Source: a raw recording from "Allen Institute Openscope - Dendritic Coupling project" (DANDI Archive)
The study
Awake, head-fixed mice, free to run on a wheel, watch Gabor sequences or natural movies that are sometimes pattern-violating, while two depths of visual cortex are imaged at once. The project asks whether coupling between apical dendrites and cell bodies depends on how well input matches prediction.

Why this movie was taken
It is one excerpt of many sessions, not chosen for its content. Female mouse 641331 (Rbp4-Cre;Camk2a-tTA;Ai93, 166 days), primary visual cortex; layer 5 pyramidal neurons express GCaMP6f (brighter when calcium rises). Left: nominal depth 20 µm, aimed at apical dendrites. Right: 365 µm, aimed at cell bodies. Contrast is set separately; bright cells can ghost at the same spot in the other panel. Two-photon, 6.8 Hz, two raw frames averaged per frame (about 0.3 s), smoothed (more on the right), 3-frame running mean, so fast events are blurred. Authors motion-corrected it; scale unknown. Clip 0 to 39.56 s. Movies: 'Touch of Evil' reversed then forward 0.7-9.7 s; 'flower' forward then reversed 10.7-19.7 s; 'worms' reversed 20.7-29.7 s; 'Touch of Evil' reversed then forward 30.7-39.6 s; blank screen for 1 s between. Wheel speed is 0 until about 6 s, then variable running up to about 60 cm/s.

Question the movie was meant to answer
Does fluorescence change in either plane, where and when, and is any change related to the other plane, the movies or running?

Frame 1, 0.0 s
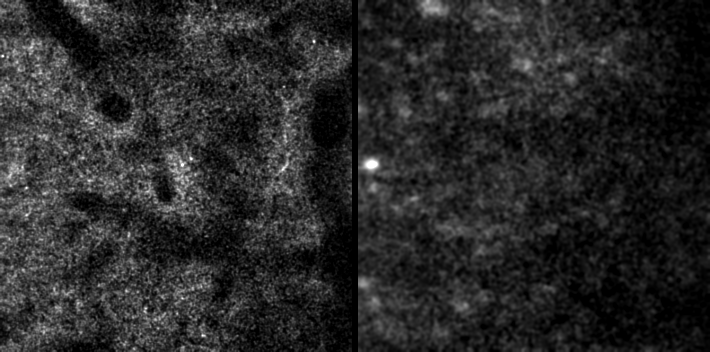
Layer 5 pyramidal neurons of mouse primary visual cortex span two compartments here: cell bodies deep in the cortex, and apical dendrites that climb to branch as tufts near the pia. In other work, basal dendrites and the soma receive much of the feedforward drive, while the tufts receive feedback from higher areas, and strong tuft input can trigger dendritic calcium spikes that promote burst firing. Back-propagating action potentials can also carry calcium upward, so shared brightening would not by itself show which compartment led. GCaMP6f reports calcium in both, and the experiment asks whether their coupling changes with predicted or unexpected images and with running.

At the start the mouse is still and faces a blank screen. In the shallow plane, fine processes form a grainy neuropil, with one short, thin segment standing out, probably a dendrite; blood vessels exclude the indicator and leave dark gaps. In the deep plane, most cell bodies are faint, consistent with low calcium, but one compact body at the edge is far brighter than its neighbours. It may be firing, or it may hold persistently high calcium or indicator; only its behaviour over time can separate these. Its matching shallow position is only faintly brighter, as optical crosstalk from the deep plane would give, so that is not evidence of a dendrite.

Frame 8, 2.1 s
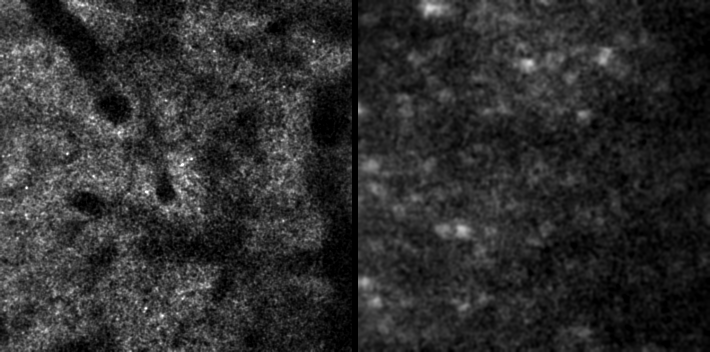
The bright deep-layer cell was firing rather than permanently bright, which settles the question left open at the start. Its GCaMP6f signal falls steadily, steeply until about 1.2 s and then more slowly, nearing its neighbours' level by 2.1 s. That decline fits calcium being pumped out after a burst, plus the indicator's own unbinding. It began before the movie came on at about 0.7 s, so the movie did not end the activity.

After onset, a few other cell bodies become active: one in the upper field brightens gradually from about 1.2 s, a second joins to its side, and an adjacent pair lower down brightens abruptly at 2.1 s. The diffuse background also rises in both planes together from about 1.2 s, probably summed activity of many fine processes, although out-of-focus light may contribute. The mouse is still, so running cannot explain this; a visual response is plausible, but so is spontaneous activity.

In the shallow plane, the thin probable dendrite fades and a small spot lights briefly near 1.2–1.8 s. Neither can be tied to a deep cell, and the vessel borders hold steady after the first frame, so nothing points to a focal shift.

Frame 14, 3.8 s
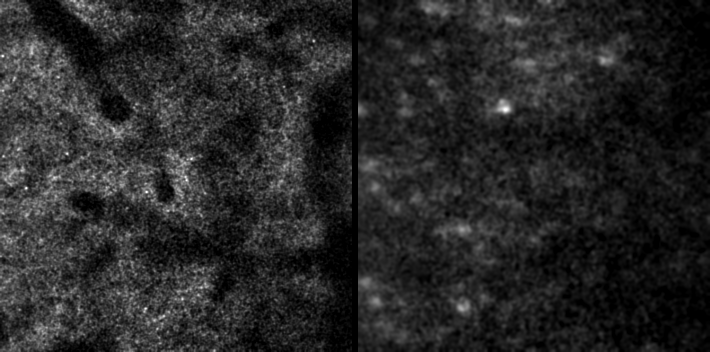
Activity in layer 5 passes from one small set of neurons to another while the mouse stays still and the reversed film plays. The brighter cell of the lower pair keeps gaining calcium until about 2.7 s, then decays to a faint signal by 3.8 s. The two upper cells also fade, one from about 2.1 s and its neighbour after about 2.7 s. Meanwhile a cell between them and the pair rises weakly from 2.4 s, holds, then steps up at 3.5–3.8 s, probably because a few early spikes were followed by a stronger burst. A cell near the bottom brightens over 2.7–3.5 s as a ring, as expected for a soma whose nucleus excludes GCaMP6f.

Such staggered firing would suit neurons tuned to different film moments, but spontaneous activity could look the same. The replay from 30.7 s offers a test, though running may differ then.

The shallow plane shows no sustained dendritic event matching these somata. Their tufts may lie outside this field, or their signals may be too weak to see.

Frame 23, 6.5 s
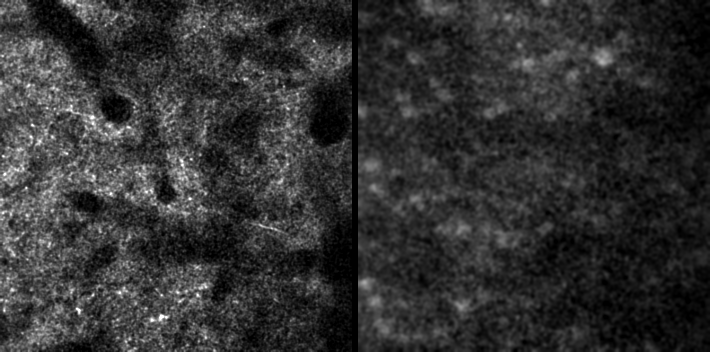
Layer 5 first falls quiet, then both planes brighten as the mouse starts to run. The cell that stepped up near 3.8 s loses most of its signal by 4.7 s and the ring-shaped soma fades more gradually, as expected when firing stops and calcium is cleared. Few deep cells stand out through 5.9 s.

Between 5.9 and 6.5 s, thin dendrite segments, scattered puncta and a compact cluster brighten across the shallow plane, along with the finer neuropil. In the deep plane only one upper soma brightens clearly, yet the diffuse background rises there by about as much as in the shallow plane. The discrete dendrites are thus a tuft event, but the diffuse rise is shared; summed neuropil activity or out-of-focus light could produce it.

Running began near 6 s. In other work, locomotion raised tuft calcium in V1 layer 5 neurons (PMC6974354), which may be happening here. Relief of tuft inhibition is an uncertain mechanism, because running raised Sst-cell activity when a screen was lit (PMC5946730). Vessel borders also change, so movement may have brought new dendrites into focus. If the film's halves are equal, playback direction switched near 5.2 s, well before this change.

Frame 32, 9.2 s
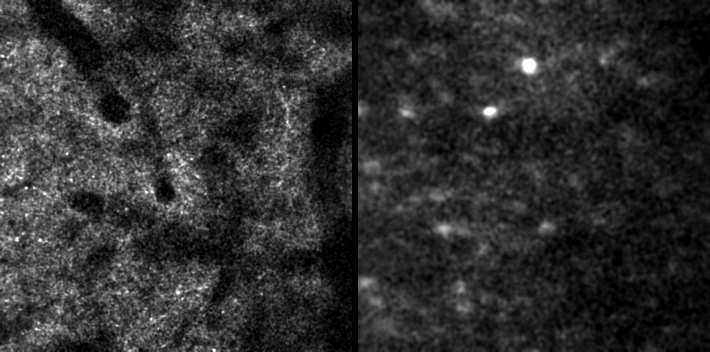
Discrete dendrites now dim while layer 5 somata fire one after another, a few strongly, on a diffuse signal that stays raised in both planes. In the shallow plane, the thin segment and compact cluster fade mostly by 7.7 s, so that dendritic event was transient and fits calcium clearance. The diffuse background, by contrast, remains near its highest level until about 8.6 s in both planes, which suits a continuing running or arousal state, though out-of-focus light may contribute.

Among the somata, the upper cell peaks near 7.1 s and decays as a neighbour rises over 7.4–7.7 s, then falls silent. At 8.3 s another cell and one lower down begin brightening. By 8.9 s the first is intense, and the upper cell above it that was weakly active near 1.8 s has jumped to equal brightness, probably after a burst; that cell stays bright at 9.2 s while the lower one declines.

Neither strong soma has an obvious shallow partner, though a process brightens briefly at 8.3 s and another emerges by 8.9 s. Running may raise their gain, but selective, staggered firing suggests image tuning or spontaneous bursts rather than uniform arousal.

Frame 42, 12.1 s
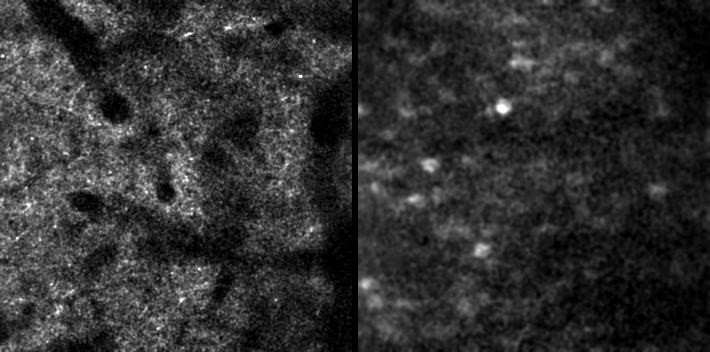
Layer 5 activity dies down as the screen goes blank, then passes to a new group of neurons once the flower film starts at 10.7 s. The two strong somata lose calcium differently: the lower is nearly dim by 10.6 s, while the upper fades by half until 10.3 s, rises again to a small second peak near 10.9 s and is dim by 11.5 s, so it probably fired again around film onset. Around 9.7–10.0 s a thin, curved neurite lights up at the deep plane's edge, probably a dendrite lying in-plane. It starts too close to film offset to call an offset response.

By 11.2 s a soma just beside the lower cell brightens sharply, peaks near 11.5 s and starts to decay. A ring-shaped soma rises more gradually, and several others join by 12.1 s. This timing suits a visual response to the new film, though one presentation during variable running cannot prove it.

In the shallow plane, thin segments brighten briefly at 9.7–10.0 s, and others emerge near the upper edge from 11.2 s. The latter overlap the somatic response in time, but no shared cell is traceable.

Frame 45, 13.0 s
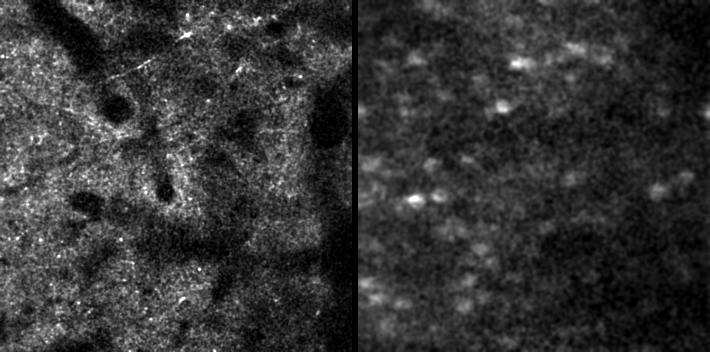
A tuft dendrite now shows calcium along a long stretch, the clearest dendritic event so far, while layer 5 reaches its highest activity yet. At 12.1 s only a short segment near the upper edge of the shallow plane was active; by 12.4 s the signal continues along a thin process toward the round vessel, and it persists through 13.0 s. Such branch-wide calcium could come from a dendritic spike, a back-propagating burst or strong tuft input. In other work only about 3% of tuft events in V1 layer 5 neurons were confined to single branches (PMC6974354), so this branch may belong to a larger event whose other parts lie out of plane.

In layer 5, the strong cell that peaked near 11.5 s keeps decaying, as do the ring-shaped soma and a lower one. More somata join than leave: about nine are active together at 13.0 s, against five at most before 12 s. A lower adjacent pair brightens from about 12.7 s, and an upper soma jumps at 13.0 s. The dendrite lit first, but without a traceable connection that order does not show dendrite driving soma. The flower film and running both remain possible contributors.

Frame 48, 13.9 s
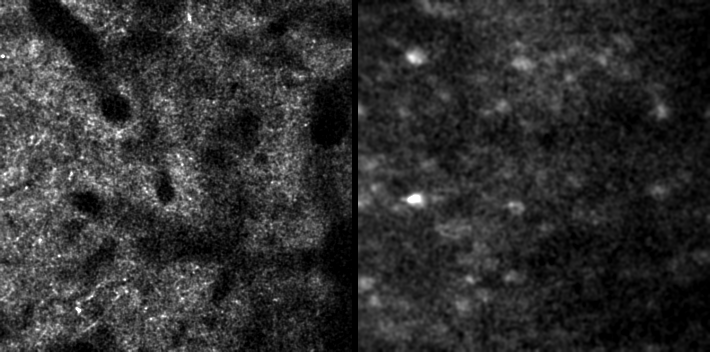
Calcium leaves one tuft dendrite and appears in another, while layer 5 stays widely active. About eleven somata are active together near 13.3 s and about eight still are at 13.9 s. The long process near the round vessel dims sharply by 13.3 s and is essentially gone by 13.6 s, fast enough for GCaMP6f reporting the end of a brief dendritic event. From 13.6 s a beaded process lights up at the opposite, lower end of the shallow plane and lengthens by 13.9 s. The larger vessels barely change, but a small one near the first dendrite softens, so a slight tilt may contribute to this exchange.

The lower adjacent pair separates: one soma gains calcium until about 13.6 s and stays intense, while its neighbour fades, so they probably receive different effective input. An upper-left soma climbs over the same period and holds; the one that jumped at 13.0 s dims only by 13.9 s. A weak ring-shaped soma appears from 13.3 s. The somatic rises begin before the new dendrite lights, but no connection is traceable.

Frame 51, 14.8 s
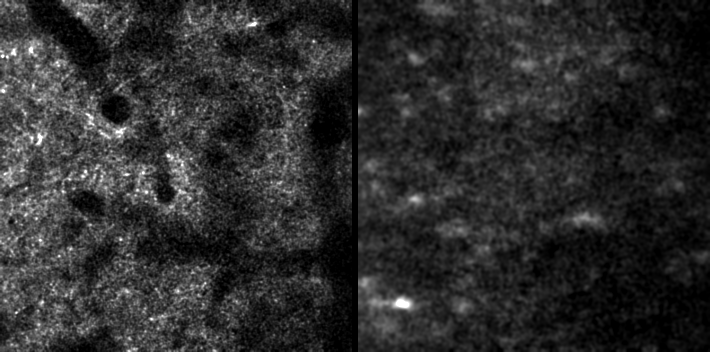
Layer 5 firing thins sharply and hands over again: about eight somata were active at 13.9 s, but only three are by 14.2 s. The intense soma of the lower pair loses calcium steadily from 14.2 s, and the upper-left soma fades alongside it, as expected once their bursts end. The weak ring-shaped soma nearly vanishes by 14.2 s. A soma near the bottom appears faintly at 14.2 s and climbs to become the brightest cell by 14.8 s, probably through a burst, although frame averaging may stretch its rise. A dimmer, elongated patch farther across brightens from 14.5 s. This turnover again suits selective image responses or spontaneous bursts more than uniform arousal.

In the shallow plane, the beaded process stays bright at 14.2 s, then is largely gone by 14.5 s. Puncta and short processes beside the round vessel appear as it goes, along with a segment near the upper edge. The vessel borders hold steady across this step, so the exchange more likely reflects calcium moving to other dendrites than a change of focus. The new soma has no traceable shallow partner.

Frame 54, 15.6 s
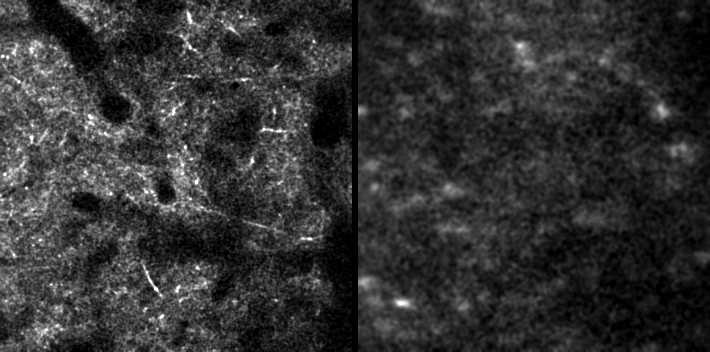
Many tuft dendrites now carry calcium at once, the most widespread shallow event since running began. From 15.4 s, thin segments light up near the upper edge, along a horizontal process, between the large vessels and along a long oblique branch; by 15.6 s a curved segment lower down has brightened strongly. The oblique branch and a process beside the round vessel follow the same paths that lit near running onset at 6.5 s, so the same dendrites are active again. In other work, tuft events in V1 layer 5 neurons are mostly widespread across the tuft and coupled to the soma (PMC6974354), so one or a few tufts could account for the pattern. Vessel borders also change slightly, so movement may be bringing some dendrites into focus.

If the flower film's halves are equal, playback reversed near 15.2 s, close to this onset. That makes a response possible but unproven, especially as the temporal averaging blurs timing.

In layer 5, the brightest soma holds through 15.1 s and then declines, and the elongated patch fades. Another soma brightens from 15.1 s, and a thin process leading to it becomes visible by 15.4 s, probably its dendrite sharing the calcium rise. It lies within the deep plane, so it does not link soma to tuft.

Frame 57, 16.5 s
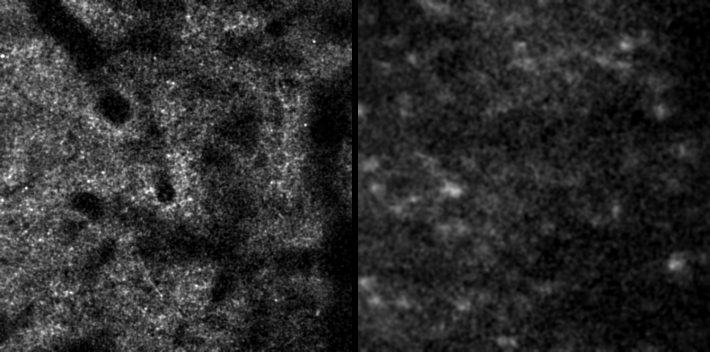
The widespread tuft event ends within about a second, while layer 5 firing moves to other somata. The shallow dendrites still carry calcium at 15.9 s. By 16.2 s most upper and oblique segments have dimmed, but the curved lower one outlasts them and is nearly gone by 16.5 s. This speed fits GCaMP6f after a brief event, and the uneven ending might mean the branches differed in drive. Yet vessel outlines and neuropil texture change at 16.2 s, so dendrites may partly have left focus.

In layer 5, the formerly brightest soma is faint by 16.2 s. The thin process fades before the soma it leads to, as expected if a slender dendrite clears calcium faster. A ring-shaped neighbour peaks near 15.9 s and declines. Meanwhile a left-central soma climbs until 16.2 s, an upper soma brightens gradually, and another far below the fading pair appears at 16.2 s and strengthens. Somatic activity therefore outlasts the tuft event, though no shared neuron is traceable.

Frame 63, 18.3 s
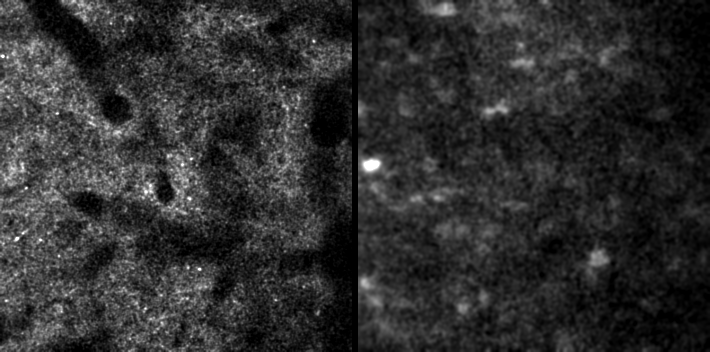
Layer 5 firing thins out and then resumes in a different set of neurons, while the tuft plane stays mostly quiet. The left-central soma is faint by 17.1 s, and the bright lower soma loses its calcium more slowly, to near background by 17.7 s, as expected once their bursts stop. As they fade, the small upper-central soma that burst at 8.9 s brightens from 17.1 s. It peaks around 17.4–17.7 s, then dims as the soma beside it, last strong at 11.5 s, brightens; each has fired without the other, so these are two neighbouring neurons.

The strongest event is at the deep plane's edge, where the soma that was bright at 0 s jumps from near background at 17.7 s and stays intense through 18.3 s, probably from a high-frequency burst. It first fired during rest and a blank screen and now fires during running and a film, so neither is required. Another soma, lower and across the field, appears at 18.0 s, and thin neurites below the edge soma gain a little calcium.

Only scattered puncta brighten in the shallow plane, with no branch-wide event. Strong somatic firing thus occurs without a visible tuft response, although this neuron's tuft may lie outside the field.

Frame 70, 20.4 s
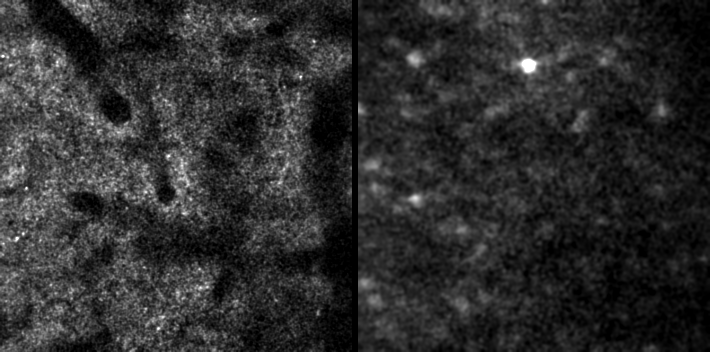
Layer 5 hands its firing to new neurons as the flower film ends, and one fires strongly during the blank. The intense edge soma dims from 18.6 s but keeps some calcium at 20.4 s, a slow decline that suggests a large load or a few continuing spikes. The lower, distant soma is nearly gone by 19.5 s.

By 19.5 s the upper-left soma and the brighter soma of the lower pair are active again, the same two that rose together at 13.0–13.9 s. Both peak around 19.8–20.1 s, then fade. Two shared episodes hint at common input, though chance is possible. They began before film offset at about 19.7 s, so offset did not start them. The upper soma that burst near 9 s appears at 20.1 s and becomes intense by 20.4 s, probably through another burst. An offset response, running or spontaneous firing could explain it.

The tuft plane shows no branch-wide event. Puncta by the small vessel fade, while a short segment near the lower far side brightens to a peak near 19.2 s and then partly fades, a local dendritic or axonal signal without a traceable soma.

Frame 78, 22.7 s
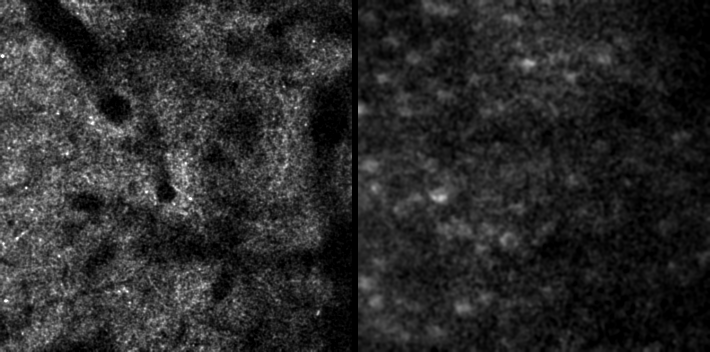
A burst in layer 5 ends as the "worms" film begins, and only one new soma clearly takes over. The intense upper-central soma peaks around 20.7 s, stays very bright at 21.3 s, then fades and is faint by 22.4 s, as expected once spiking stops and calcium is cleared. Its burst began in the blank, so the new film did not start it. The upper-left soma and the first soma of the lower pair are much dimmer by 21.3 s.

The other soma of that pair, which rose with it at 13.0 s, now fires after it instead: it appears by 21.3 s, peaks near 21.6–21.8 s and dims into a crescent, probably cytoplasm around a nucleus that excludes GCaMP6f. Its rise follows film onset by roughly half a second, so a visual response is plausible, but running or spontaneous firing could also explain it.

In the tuft plane, puncta beside the round vessel and near the left edge brighten by 21.3 s, and the short far-side segment that peaked near 19.2 s recovers gradually. These signals are weak and scattered, suggesting local dendritic or axonal activity rather than a widespread tuft event, with no traceable link to the new soma.

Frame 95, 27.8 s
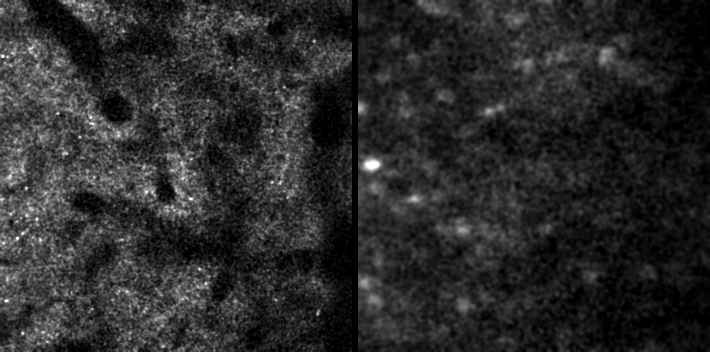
Layer 5 keeps passing strong, brief activity from soma to soma during the reversed "worms" film, without a comparable tuft event. The crescent-shaped soma is faint by 23.6 s, when a lower neighbour and an upper-right soma are brighter. The upper-right soma is still bright at 24.5 s, joined by an upper-left one and by two near the lower far corner, and all are much dimmer by 25.4 s, when a soma near the top becomes intense. The small upper-central soma, weak at 26.0 s, is intense by 26.9 s and dim again at 27.8 s, probably a burst, while its neighbour stays quiet.

The left-edge soma brightens weakly near 25.1 s, falls back, then climbs from 26.9 s to an intense peak near 27.5 s, its third strong episode, and two lower somata brighten modestly with it. Film direction never switches here, so no reversal explains these handovers; image tuning, running and spontaneous firing remain possible.

The tufts show flickering puncta, the short segment near the lower far side, which stays lit through most of this film, and a short oblique segment near the left edge, already present at 22.7 s. The small vessel's outline shifts slightly, so tilt may contribute.

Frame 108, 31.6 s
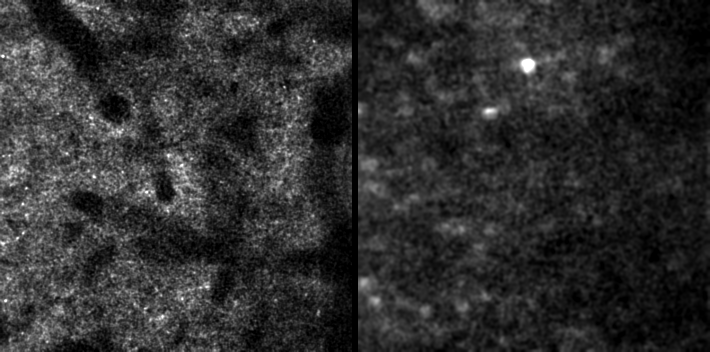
Layer 5 falls quiet for about two seconds, then two neurons fire soon after "Touch of Evil" returns. The left-edge soma loses its calcium quickly, dim by 28.9 s, and the small upper-central soma fades with it. This lull starts before the blank at about 29.7 s, so loss of the image did not cause it.

Both somata that fire next are faint at 31.0 s. By 31.6 s an upper one is intense, probably after a burst, and the small upper-central soma is bright while its neighbour stays dim. The rise falls within a second of film onset, so a visual response is plausible. The same upper soma also brightened within a second of onset in the first showing, but weakly and gradually; running now differs. It has also burst near 9 and 20.4 s, so the match is suggestive rather than proof. The diffuse background climbs in both planes too, as it did after the first onset.

In the tuft plane, the short segment near the lower far side, lit on and off since about 19 s, reaches its brightest near 29.2 s while somata are quiet, then fades by 30.4 s. No branch-wide event accompanies the new somatic firing.

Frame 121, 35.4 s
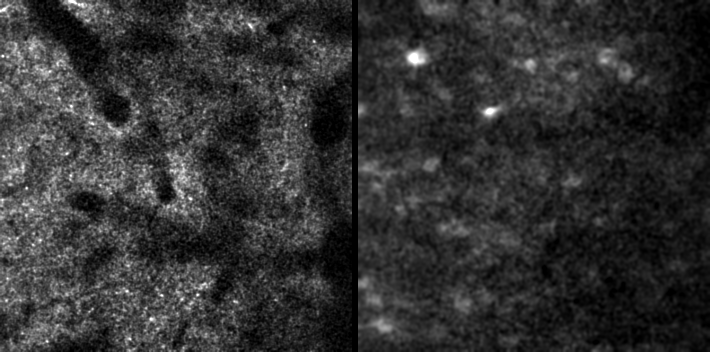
The repeated film does not replay the earlier layer 5 sequence, which weakens a purely image-driven account. Across the visible somata, the two showings resemble each other no more than misaligned stretches do. In the first showing one soma stepped up about 3 s after film onset and few stood out a second or two later. Now layer 5 is quiet at 33.7–34.2 s and active afterwards. One parallel goes the other way: an upper-right soma brightens modestly about 2 s after onset, near 33 s, as it did near 2.7 s, although among so many cells a chance match is possible. Running differs between showings, so it may change which neurons respond; spontaneous firing is the other candidate.

The intense upper soma peaks around 32.2 s and loses most of its calcium by 33.7 s, leaving a faint tail. The small upper-central soma fades sooner, by 32.8 s, then fires again by 34.8 s, along with a left-central soma that is already dimming at 35.4 s. An upper-left soma becomes intense only at 35.4 s, close to the film's probable reversal near 35.2 s, though one coincidence proves little.

In the tuft plane, puncta beside the round vessel flicker at 34.2 s and short segments near the upper edge appear at 35.4 s, without a traceable somatic partner.

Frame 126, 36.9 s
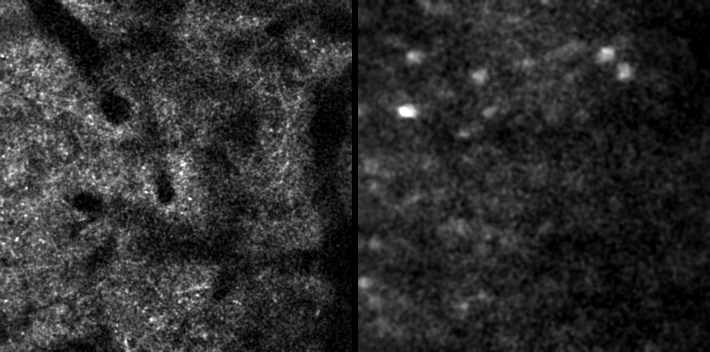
Layer 5 firing spreads to more neurons just after the film's probable reversal near 35.2 s. Two neighbouring upper-right somata, faint at 35.4 s, brighten together, peak around 36.0-36.3 s and decline together. Unlike the earlier lower pair, which diverged, these two may share input or tuning, though coincidence is possible. The upper-left soma peaks near 35.7-36.0 s and is dim by 36.9 s, while the elongated profile's bright end decays more gradually. A soma below the upper-left one appears at 36.3 s and is intense by 36.6 s, probably through a burst, as an upper-central soma rises more modestly. Few somata stood out at the matching point of the first showing, so the reversal alone does not explain this; running differs too.

In the tuft plane, the upper-edge segment fades by 36.6 s. A short lower process lights at 36.0 s and persists, and a thin one beside the round vessel appears around the same time. These are local signals without a traceable soma, and the small vessel's changing outline leaves tilt possible.

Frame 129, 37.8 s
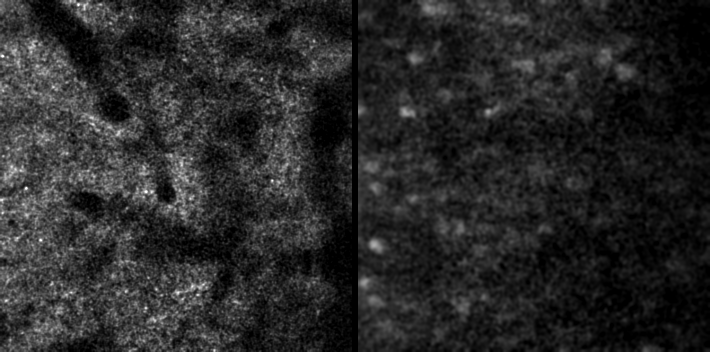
Layer 5 activity subsides while the film continues, so the firing after the probable reversal was a brief episode rather than a lasting change in gain. The intense soma below the upper-left one holds its calcium through 37.2 s, drops clearly by 37.5 s and is modest by 37.8 s, as expected when a burst stops and calcium is cleared. The upper-central soma loses most of its signal sooner, and the upper-right pair keeps fading together, still compatible with shared input. Only one soma, near the lower left edge, gains calcium, rising moderately by 37.5 s and holding. A small slanted central profile also persists while its neighbour fades, so clearance or residual firing differs between cells.

In the tuft plane, the short lower process stays active, while a thin process beneath the round vessel becomes clearer by 37.5 s. A nearby small vessel blurs at that step, so slight tilt may contribute, and neither process has a traceable soma.

